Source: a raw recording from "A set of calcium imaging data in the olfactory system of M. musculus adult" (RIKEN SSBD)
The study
In vivo two-photon GCaMP imaging of the adult mouse olfactory system, from sensory neurons to mitral/tufted cells. The collection was made to compare activity during nasal airflow (natural breathing, artificial sniffing or continuous flow) and during odors at several dilutions.

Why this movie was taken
It is one of a series with benzaldehyde or valeraldehyde under periodic or continuous airflow. Here the label indicates valeraldehyde 1:100 with periodic airflow, one artificial sniff per 0.6 s (inferred). The tissue is olfactory bulb, mitral/tufted cells, probably their dendrites in glomeruli (inferred); GCaMP variant not recorded. Both panels show the same 509 x 24 µm strip, about 0.66 µm per displayed pixel. Top: gray fluorescence, fixed contrast, lightly smoothed. Bottom: dF/F against the mean of 39-44 s, blurred 4 µm: black no change, red +30%, yellow +80%, white +150% or more, blue -25%, cyan -50%. 395 frames, 0.106 s apart, each the mean of 3 scans, cover 39.0-80.8 s of an 81 s recording. Odor times are unknown, so odor may overlap the baseline. No motion or bleaching correction; detector offset not subtracted. No structure is labelled.

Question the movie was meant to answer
Does fluorescence along the strip change during periodic airflow and valeraldehyde, and if so where, when and in which direction?

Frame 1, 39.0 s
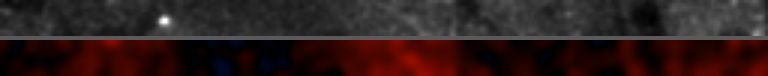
The strip probably crosses several glomeruli of the olfactory bulb, where mitral and tufted cells spread their apical dendritic tufts. Each glomerulus collects axons from sensory neurons expressing one odorant receptor type. Those axons release glutamate onto the tufts, and calcium entering the dendrites brightens GCaMP. Periglomerular and other local interneurons restrain both the axon terminals and the tufts, so a glomerulus can be excited or suppressed. Airflow matters in its own right: it delivers odor in pulses, and in other work the sensory neurons' own sensitivity to nasal pressure is thought to be the main source of breathing-locked bulb activity (PMC8007577). Here, artificial sniffs about every 0.6 s and valeraldehyde test how these drives combine.

The tissue now shows diffuse, fine-textured fluorescence, as expected of packed neuropil, broken by dim gaps that may be vessels or tissue between glomeruli. One compact, very bright spot could be a small cell body or an autofluorescent deposit. Calcium is already uneven: a central patch roughly 65-75 µm wide, about the size of a glomerulus, sits around 10-20% above its own 39-44 s mean, while neighbouring stretches are near theirs. This single frame falls inside the baseline window, so the patch may be at the peak of a sniff-locked cycle, in a spontaneous fluctuation, or already receiving odor.

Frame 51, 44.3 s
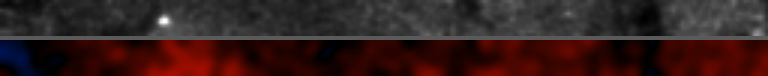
Calcium in the neuropil rises and falls along most of the strip, as expected if each artificial sniff drives many glomeruli together. The rhythm repeats every 0.60 s without a missed beat, about nine times by 44.3 s. Territory averages swing by about 5-10% on either side of their mean, and by 13% beside the compact bright spot, where the rise at 44.3 s is also strongest. Probably, airflow excites sensory axons, their glutamate depolarizes the tufts, and calcium is cleared before the next sniff. Companion recordings under continuous airflow lack this rhythm, which ties it to the airflow pulses.

The territories share the rhythm but not its exact timing. Tufts beside the bright spot and between the two dim gaps rise first, and those beyond the second gap follow about 0.1 s later, so input or inhibition probably differs between glomeruli. Such regional timing also argues against fluctuating laser power.

The central patch at 39.0 s was part of this rhythm. Tissue at the end nearest the bright spot barely follows it and may receive little airflow-driven input. The spot itself saturates the display, so its own activity cannot be judged. No sustained odor response stands out.

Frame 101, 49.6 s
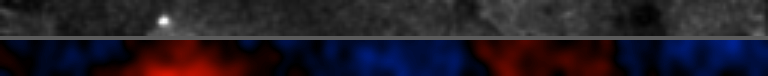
The glomeruli keep following each sniff, and no odor response is visible yet. The 0.60 s rhythm continues through all nine cycles from 44.3 to 49.6 s with little change in size, so sensory drive from the airflow is steady and shows no obvious adaptation.

At 49.6 s one sniff is caught in mid-rise. Tufts beside the bright spot are about 12% above their mean and those between the two dim gaps about 6%, while tissue before the first gap and beyond the second is still 6-7% low. This looks like two glomeruli excited and the rest suppressed, but it is a timing difference: the same two territories lead in cycle after cycle, by about 0.1 s over the tissue beyond the second gap, and the rest then follows.

Stronger or faster sensory input, or weaker local inhibition, could make a glomerulus lead; the movie does not separate these. In other work, mitral and tufted responses imaged after single inhalations of odor also vary in latency from cell to cell (PMC6597857). Borders near the dim gaps and a spot that stays in place argue against bulk movement.

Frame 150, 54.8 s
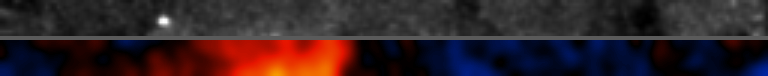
One glomerulus-sized territory between the bright spot and the first dim gap now breaks away from the shared rhythm. From 49.6 to 54.6 s the neuropil rises and falls every 0.60 s exactly as before, with swings of about 5-13% and the last ordinary peak at 54.5-54.6 s. At 54.8 s most tissue is near or slightly below its mean, but calcium in this roughly 80 µm territory averages about 30-35% above its own and reaches 50-60% in its core, up from baseline only 0.1 s earlier.

Its sharp far border and the unmoved bright spot argue against movement. Valeraldehyde has probably recruited receptors feeding this glomerulus, and their glutamate strongly depolarizes its tufts; a spontaneous burst remains possible. The rise begins just as the next sniff is due to start its upstroke, which fits odor carried in by that sniff. The dip elsewhere needs no lateral inhibition, since a low phase was due.

Before this, nothing in the rhythm changed in size or timing, so odor did not visibly reach these glomeruli any earlier.

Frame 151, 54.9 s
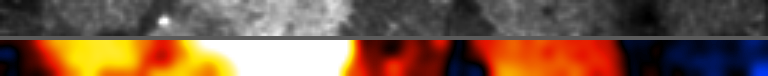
Several glomeruli now fire strongly within about 0.1 s, and they do so in sequence. The territory that led at 54.8 s climbs from about 30-35% to at least 150% above its mean, where the display saturates. Tufts on the other side of the bright spot jump from near baseline to about 75%, and those between the two dim gaps go from slightly below their mean to about 30-55%. Sharp borders and an unmoved bright spot make movement unlikely.

These rises far exceed the earlier 5-13% sniff swings, so valeraldehyde arriving with one sniff is now the best explanation. Probably, receptors with higher affinity drive their glomerulus first and hardest; in other work, higher odor concentration activates sensory neurons earlier in the sniff (PMC6325545). A larger rise also becomes visible sooner. The isolated rise at 54.8 s was therefore probably the leading edge of this response, not one glomerulus acting alone.

Tissue before the first gap has risen only about 15%, and the far end is still slightly low. The far end was also late in the airflow rhythm, so this moment cannot yet separate weak odor drive from delay, and it shows no new inhibition.

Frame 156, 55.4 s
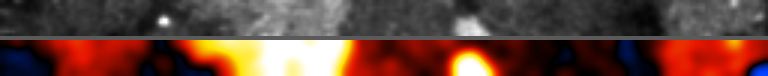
The odor response spreads through the glomeruli as a sequence lasting about half a second, roughly one sniff cycle. Tufts beyond the bright spot and between the two gaps peak near 55.0 s, at about 95% and 55%, then fall to about 20% and near baseline respectively. Tissue just before the first gap peaks at 55.1-55.2 s, at about 50-60%. The far end climbs last, from slightly below its mean to about 35% by 55.3 s. All these territories therefore receive odor-related drive, with different delays.

Inside the first gap, a sharp-edged structure about 25 µm wide appears at 55.1 s and exceeds 150% in its core by 55.2 s. It is cut off by the strip's edge. Tufted cell bodies usually measure 10-20 µm (PMC11881907), so the margin of another glomerulus is at least as likely as a cell body. Being strong but late, it weakens the idea that stronger input always fires first; local inhibition or slower receptor activation may delay it. The leading glomerulus declines only slightly, probably because its input is sustained, though slow GCaMP decay and display saturation could contribute.

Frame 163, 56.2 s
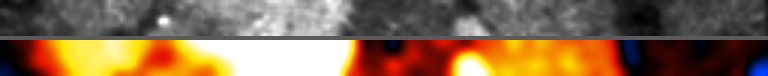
The glomeruli keep following the sniffs during the probable odor response, but each does so in its own way. Tufts beyond the bright spot rise again to about 105% by 55.7 s, drop to roughly 30% at 56.0 s and return to about 95% by 56.2 s. The leading glomerulus moves with them on a higher floor, never falling far below 100% in its core. Peaks about 0.6 s apart fit one volley of sensory input per sniff. The neighbour's fast fall suggests that slow GCaMP decay alone does not hold the leader up; persistent receptor or tuft drive is more likely.

Tufts between the gaps stay near baseline at the 55.7 s peak, dip slightly, then climb to about 60% by 56.2 s. They skip the second odor sniff, perhaps through inhibition after their first burst. A companion recording with the same label shows the same skip, so it is probably a property of this glomerulus under these conditions. The far end also pulses, with a second, smaller peak of about 24% at 55.8-55.9 s before returning near baseline at 56.2 s; its decline suggests adaptation or suppression, and its peaks fall between those of the others. The structure in the first gap stays near saturation.

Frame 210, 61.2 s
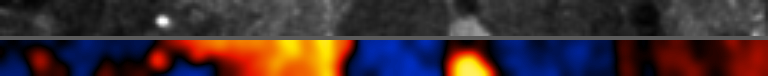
The odor response lasts for ten sniffs and then ends abruptly. Tufts beyond the bright spot pulse every 0.6 s, with peaks easing from about 100% to 80% and troughs near 20%. Those between the gaps ease from about 60% to 40%, and the leading glomerulus keeps saturating. The last odor pulse comes at 60.4-60.5 s. Half a second later the tufts beyond the bright spot are at baseline, and by 61.2 s the leading glomerulus has dropped to about 60%. The sniff due near 61.0 s gives the responding tufts no large pulse, yet the far end still rises at 61.2 s, so valeraldehyde has probably gone while airflow continues. The mild decline over ten sniffs fits modest receptor adaptation.

Tissue before the first gap loses its response earlier: after its first burst its peaks are only about 15%, shrinking to about 5%, and it then settles 10-15% below its mean. Inhibition by local interneurons or receptor adaptation is plausible.

The structure in the first gap fades from saturation to about 100-140%, and it pulses about half a cycle out of step with its neighbours. Its late first rise was therefore probably part of a stable odor-evoked delay, which a companion recording repeats.

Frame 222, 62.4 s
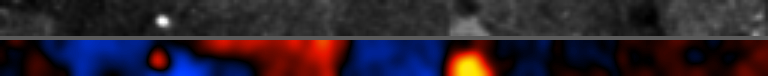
The odor response winds down while sniff-driven activity continues. Calcium in the leading glomerulus falls from about 60% to roughly 15-20% above its mean, with barely any pulse of its own. The far end still peaks at 61.2, 61.8 and 62.4 s and dips between, matching 0.6 s sniffs and showing that airflow persists. Its highs coincide with lows at the leading glomerulus's edge near the bright spot, so this end follows at a later sniff phase.

Tissue before the first gap stays 10-15% below its mean through two sniffs, and its pulses shrink to about a third of their size before odor. Tufts beyond the bright spot are about 10% low and hardly pulse at all, while those between the gaps recover to near baseline but also stay nearly flat. These glomeruli have lost most of their airflow response, which is more than a sniff trough. Persistent inhibition by local interneurons or reduced sensory input is probable; after prolonged odor, other work traced weaker glomerular responses to the periphery (PMC4585128).

The gap structure remains about 70-125% up and pulses with each sniff, dipping at 61.8 and 62.3 s, so sniff-locked drive rides on its slow decay.

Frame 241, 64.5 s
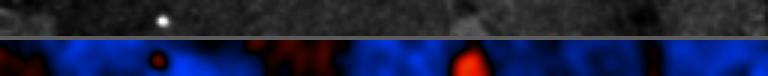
The odor response is nearly over, and most glomeruli now answer the airflow less than before it began. The leading glomerulus falls from about 20% to 2-5% above its mean, so its sustained sensory drive has largely gone. The gap structure falls from about 80-100% to 30%, halving in roughly 1 s while still pulsing. That suits slow calcium clearance, perhaps in a cell body, on top of weak sniff drive.

Tufts beyond the bright spot stay about 12% low with almost no sniff pulse, and tissue before the first gap 10-15% low with small ones. The far end keeps clear pulses at 63.0, 63.6 and 64.2 s on a sinking floor. Airflow therefore continues, but the tufts that responded strongly to odor follow it poorly, through lingering interneuron inhibition or adapted receptors. Bleaching is a weak explanation: in a companion valeraldehyde recording under continuous airflow, the same territories stay within about 5% of their means.

The change at the bright spot falls from about 10-15% to zero and sits off its centre. The spot has moved by less than 1 µm since the odor period, so this signal is probably slight tissue movement mixed with neighbouring neuropil.

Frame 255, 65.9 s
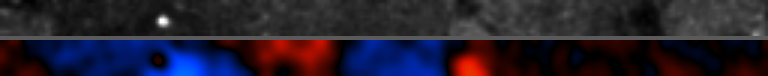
Sniff-driven activity is returning in some glomeruli while others stay suppressed. Tufts in the leading glomerulus rise to about 12-14% above their mean at 64.7, 65.3 and 65.8 s and fall to 2-3% between. Those between the gaps peak with them, from about 8-10% below their mean to near it. The far end reaches its mean about 0.1 s later each time, at 64.8, 65.4 and 65.9 s, as it did before the odor, so its delay belongs to this glomerulus and not to the odor response. The 0.6 s spacing fits one volley of sensory input per artificial sniff, and the low state at 64.5 s was partly a sniff trough.

Tissue before the first gap stays about 8-15% low, and tufts beside the bright spot 10-20% low with only faint pulses. Such local, weakened responses favour lingering interneuron inhibition or adapted receptors, since uniform bleaching would not spare the neighbours; sub-micron movement may add a little beside the spot.

The gap structure stops its steep fall, holding near 15-40% with small pulses, so weak sniff drive probably now sustains it.

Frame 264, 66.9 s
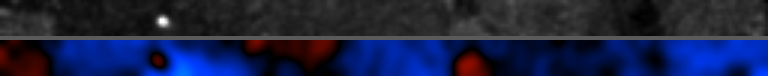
The glomeruli complete one sniff cycle, and their tufts respond in sequence. Calcium sinks across most of the strip by 66.3 s, when the leading glomerulus is near baseline and the far end about 13% below its mean. The leading glomerulus and the tufts between the gaps rise together, peaking at 66.5 s at about 23% and 7%. The far end is still 8% low then and reaches baseline at 66.6 s, and all have fallen again by 66.9 s. This delay of about 0.1 s at the far end matches earlier cycles, so it probably reflects each glomerulus's input strength, receptor sensitivity or local inhibition. The odor leader has no head start over the tufts between the gaps here, so its first place at odor onset was specific to valeraldehyde.

Tufts beyond the bright spot now rise from about 14% low to 4% low, their clearest pulse since the odor ended, so sniff drive is beginning to reach them again. Tissue before the first gap stays about 11-14% low, consistent with lingering inhibition or adaptation.

The gap structure slips from about 30% to 15% without a clear pulse.

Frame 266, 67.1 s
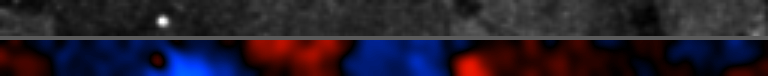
The next sniff reaches the glomeruli, and their tufts repeat the timing of one cycle earlier. Calcium in the leading glomerulus climbs from near baseline to about 12% above its mean by 67.1 s, 0.6 s after its last peak. Tufts between the gaps rise in the same frames, from about 5% low to 5% up, while the far end is still climbing from about 17% low toward its mean. The repeated delay at the far end makes it more likely a property of that glomerulus, such as input strength or local inhibition, than chance.

The gap structure goes from about 15% to 27% at 67.0 s, together with the leader, so it probably still receives some sniff drive. During the odor it pulsed half a cycle away from its neighbours, so that delay was probably odor-specific.

Tissue before the first gap stays 11-15% low and tufts beside the bright spot about 15-18% low; lingering inhibition or adaptation still appears to mute their sniff response.

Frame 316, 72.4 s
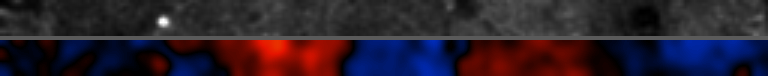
The glomeruli have settled back into following every sniff, with peaks 0.60 s apart throughout. The leading glomerulus swings between about its mean and 15-25% above it, a larger pulse than before the odor. Tufts between the gaps swing between slightly low and nearly 10% up, as they did before it. The far end also pulses with every sniff, from 10-15% low up to its mean or slightly above, about 0.07 s behind the leader.

The airflow response returns gradually where it was muted. Tufts beside the bright spot pulse by about 5% at 67 s and by about 15% at 72 s, their peaks climbing from about 15% low to their mean while their troughs stay low. Tufts beyond the spot regain most of their earlier pulse. Growing pulses suggest that inhibition lifts or receptors recover over about ten seconds.

The gap structure pulses up to about 30% near 69 s, then settles close to baseline. Its odor-driven calcium has probably cleared, leaving mainly sniff drive.

Tissue before the first gap stays about 8-15% low, but it too pulses with the sniffs at less than half its earlier size, so its drive is muted, not absent.

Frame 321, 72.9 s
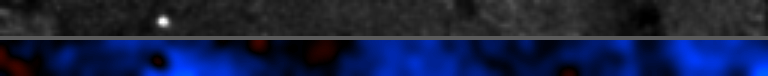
The glomeruli pass from sniff peak to trough within about 0.4 s, showing how quickly tuft calcium falls between sensory volleys. The leading glomerulus crests near 22% above its mean at 72.5 s and reaches about baseline by 72.9 s, while tufts between the gaps go from about 9% up to 5% low. Reduced glutamate drive and calcium clearance probably suffice; inhibition may hasten the fall.

The far end rises from about 10% low to its mean at 72.5-72.6 s, slightly behind the leader, then drops to about 17% low, a little below its usual troughs.

Tissue before the first gap briefly lifts from about 11% to 5% low, so its input is muted rather than absent; a static focal shift or bleaching alone would not produce this pulse. Tufts beside the bright spot reach their mean at the peak and return to about 16% low. That full-sized pulse shows that the sniff response there has largely recovered, even though its troughs have not.

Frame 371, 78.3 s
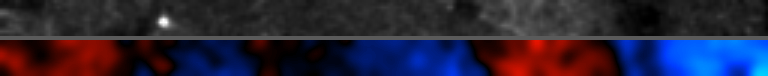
The glomeruli lose their shared sniff rhythm and switch, within a second, to a steady, divided state. The last sniff peak came at 72.5-72.6 s and the one due near 73.1 s never appears. Far-end calcium instead falls to about 30% below its mean by 73.7 s, deeper than any sniff trough. Tufts between the gaps rise to about 22% over the same 0.7 s, and those beyond the bright spot to about 5-10%. Airflow has probably stopped: companion recordings make the same switch near 73 s, including those under continuous airflow, so the change is not merely from pulses to continuous flow.

The far end thus probably depends on airflow for a standing calcium level as well as for its pulses. The rising tufts may be released from airflow-driven inhibition; in other work, some tufted cells are suppressed by inhaling clean air (PMC6597857). The rise between the gaps eases to about 15% by 75.7 s, as activity might. A focal shift is hard to rule out but not needed, since the switch recurs at the same time across recordings and the bright spot moves less than 1 µm.

The leading glomerulus stays near its mean and tissue before the first gap about 12% low.

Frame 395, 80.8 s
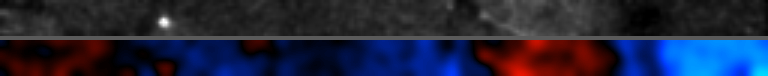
The glomeruli stay in the divided state without returning to the sniff rhythm. No 0.6 s pulse remains in the leading glomerulus, which stays near or slightly below its mean, or at the far end, which holds 30-35% low. This strengthens the idea that airflow has stopped, so sensory axons no longer deliver synchronized volleys.

Tufts between the gaps hold around 10-20% above their mean with only small fluctuations, while those beyond the bright spot stay about 3-9% up. Lost drive could explain the far end's low, but less easily these rises, unless tufts were released from airflow-driven inhibition. A thin, dendrite-like process stays visible along one border of the territory between the gaps, as sustained calcium in its dendrites would show. The tissue has drifted by less than 1 µm sideways or along the strip, and the same state follows at the same time in companion recordings, so a change of activity is more likely than a change of focus.

Tissue before the first gap remains about 10% low without airflow, so its low level there is not simply a muted sniff response.

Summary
Sensory axons release glutamate onto mitral and tufted dendrites in each glomerulus, and the resulting calcium entry brightens GCaMP; local interneurons restrain both axons and dendrites. From 39 to 54.6 s, calcium in most of the strip rose and fell every 0.60 s by about 5-13% either side of its mean, driven by artificial sniffs. At 54.8-54.9 s one glomerulus-sized territory rose beyond 150%, and others joined over about half a second, probably as valeraldehyde arrived. A compact structure in the first gap joined late, at 55.1 s, and also exceeded 150%. Ten odor pulses followed, each territory with its own amplitude and timing, and the response ended abruptly after 60.5 s. Sniff pulses then nearly vanished in several responding glomeruli, which lay 10-20% low, while the far end kept pulsing. They regrew from about 65 to 72 s. After the sniff at 72.5 s the rhythm stopped, the far end fell by about 30%, and tufts between the gaps rose by about 20%, probably because airflow stopped.

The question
Largely answered. Fluorescence changes along the strip with both airflow and odor. The 0.60 s rhythm is resolved from 39 to 72.6 s, continues across most of the strip without odor, and is absent before odor in companion recordings under continuous airflow, so airflow pulses drive it. The large rise from 54.8 to 60.5 s is strongest between the bright spot and first gap. It recurs in the second recording with this label and under continuous airflow with valeraldehyde, whereas benzaldehyde recordings give a different pattern, so odor is the best explanation. Decreases of about 10-20% follow, mainly on both sides of the bright spot and before the first gap. Whether they are inhibition or adapted receptors is not shown, and stimulus times are inferred from the signals.

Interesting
First, the gap structure answered late yet strongly, pulsed about half a cycle out of step with its neighbours during odor, and rejoined their phase afterwards. The second recording repeats the offset, so confidence in the timing is high. The structure's identity is uncertain: it is wider than most tufted cell bodies and could be another glomerulus's edge. A z-stack, sparse labelling and a larger field would test this.

Second, glomeruli on both sides of the bright spot and before the first gap lost most of their airflow response after odor, then regained it partly over about ten seconds, while the far end was spared. This could be lasting inhibition or receptor adaptation; bleaching fits poorly, because the pulses themselves shrank and regrew. I am fairly confident that it is local. Imaging of axon terminals and local GABA receptor block would separate the two.

Third, timing within the sniff is a stable property of each territory. Without odor, tufts beside the bright spot and between the gaps lead and the far end trails by about 0.1 s, in many cycles and in two recordings. Valeraldehyde puts a different glomerulus first. Confidence in the order is high and in its cause low. Faster imaging across dilutions and airflow rates, aligned to recorded sniffs, would test it.

